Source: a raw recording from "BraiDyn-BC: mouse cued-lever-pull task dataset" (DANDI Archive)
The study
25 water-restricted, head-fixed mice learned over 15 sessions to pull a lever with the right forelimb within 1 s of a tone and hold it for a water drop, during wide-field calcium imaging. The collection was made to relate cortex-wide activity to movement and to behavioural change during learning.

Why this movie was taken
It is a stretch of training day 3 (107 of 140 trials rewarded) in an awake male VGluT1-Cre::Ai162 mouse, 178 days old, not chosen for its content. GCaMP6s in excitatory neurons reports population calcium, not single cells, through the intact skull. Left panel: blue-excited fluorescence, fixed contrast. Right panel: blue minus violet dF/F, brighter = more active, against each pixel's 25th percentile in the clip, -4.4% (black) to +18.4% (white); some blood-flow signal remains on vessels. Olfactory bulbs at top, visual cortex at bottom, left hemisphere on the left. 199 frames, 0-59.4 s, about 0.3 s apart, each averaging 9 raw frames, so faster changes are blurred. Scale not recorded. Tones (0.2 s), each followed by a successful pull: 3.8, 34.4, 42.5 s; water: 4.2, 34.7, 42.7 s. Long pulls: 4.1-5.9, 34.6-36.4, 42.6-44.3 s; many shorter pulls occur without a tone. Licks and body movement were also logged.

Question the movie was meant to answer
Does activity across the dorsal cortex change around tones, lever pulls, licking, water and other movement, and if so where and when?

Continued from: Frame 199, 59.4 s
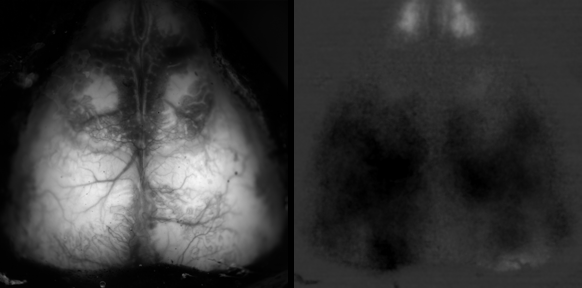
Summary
Excitatory neurons of the dorsal cortex cycle between quiet and widely active states, and every widespread bout accompanies a logged lever pull, with or without a tone. In a typical bout, frontal and anterolateral areas on both sides rise first, sometimes just before the lever moves (9.6 s). Activity then moves into limb and lateral somatosensory cortex, probably with touch and limb feedback, and collapses within about a second. The three cued pulls follow this order (4.2-7.8, 34.8-37.5 and 42.6-45.9 s), with a compact left limb focus during the hold, opposite the working forelimb. Uncued pulls at 9.9, 49.8 and 51.9 s give a similar left bias, while those at 13.8, 17.9, 26.7 and 30.3 s do not. Some bouts begin in visual and midline cortex (13.5, 26.4, 56.1 s). Visual cortex also flares independently, frontal cortex once flares without logged movement (33.3 s), and the olfactory bulbs peak 0.3-1.2 s after cortex. By 59.4 s the limb patches are in a deep trough again, fitting stillness.

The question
The movie answers partly. Activity clearly changes around all pulls: in the cued trials it is broad and frontal at 4.5, 35.1 and 42.9 s, and the left limb focus dominates by 5.1, 36.3 and 44.1 s (about 13-17%, against 9-13% on the right). That focus is the best evidence for a pull-related response, but it is weak or absent in several short uncued pulls, and another mouse in the same task shows equal or right-stronger limb activity, so it is not a general signature. No separate tone response is visible at 3.9 s, and ten missed tones in this mouse on day 9 gave no consistent response, though 0.3 s averaging could hide one. Tone, pull and water fall within 0.4 s, so their effects cannot be separated. Uncued pulls show that cue and reward are not required. Contact licking is not required either: the bouts at 9.9, 13.8, 17.9 and 56.6 s have no lick contact. Body load follows cortical activity over 2 s windows (r about 0.8 in anterolateral cortex), so wider movement contributes. Three trials cannot show learning.

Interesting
First, visual, retrosplenial and medial motor cortex rise together while limb cortex is low or near reference, within about 0.5 s before uncued pulls (13.5, 26.4, 56.1 s), and once at 2.7 s with no pull until the cue. This may be an internal state that precedes movement. In other work, cortex-wide signals predicted self-initiated pulls seconds ahead, best from limb cortex (PMC9671502). I am fairly sure of the pattern, less of its cause; image shifts stay near 0.1 pixel. Aligning it with pupil, body video and violet-channel signals, then repeating in darkness, would test it.

Second, the olfactory bulbs stay bright as cortex collapses because they lag it, by about 0.6 s on average (r 0.8); two other recordings of this mouse and one of another show a shorter lag, about 0.3 s. Sniffing that follows movement is plausible. I am confident of the delay, not of its cause; a slow blood signal remains possible. Recording respiration, or blocking one nostril, would test it.

Third, visual cortex flares on one side or in small patches (right at 24.6 and 39.0 s, left at 55.2 s). It could reflect local spontaneous activity or one-eye input. I am fairly sure it occurs. Eye tracking and covering each eye would separate these.

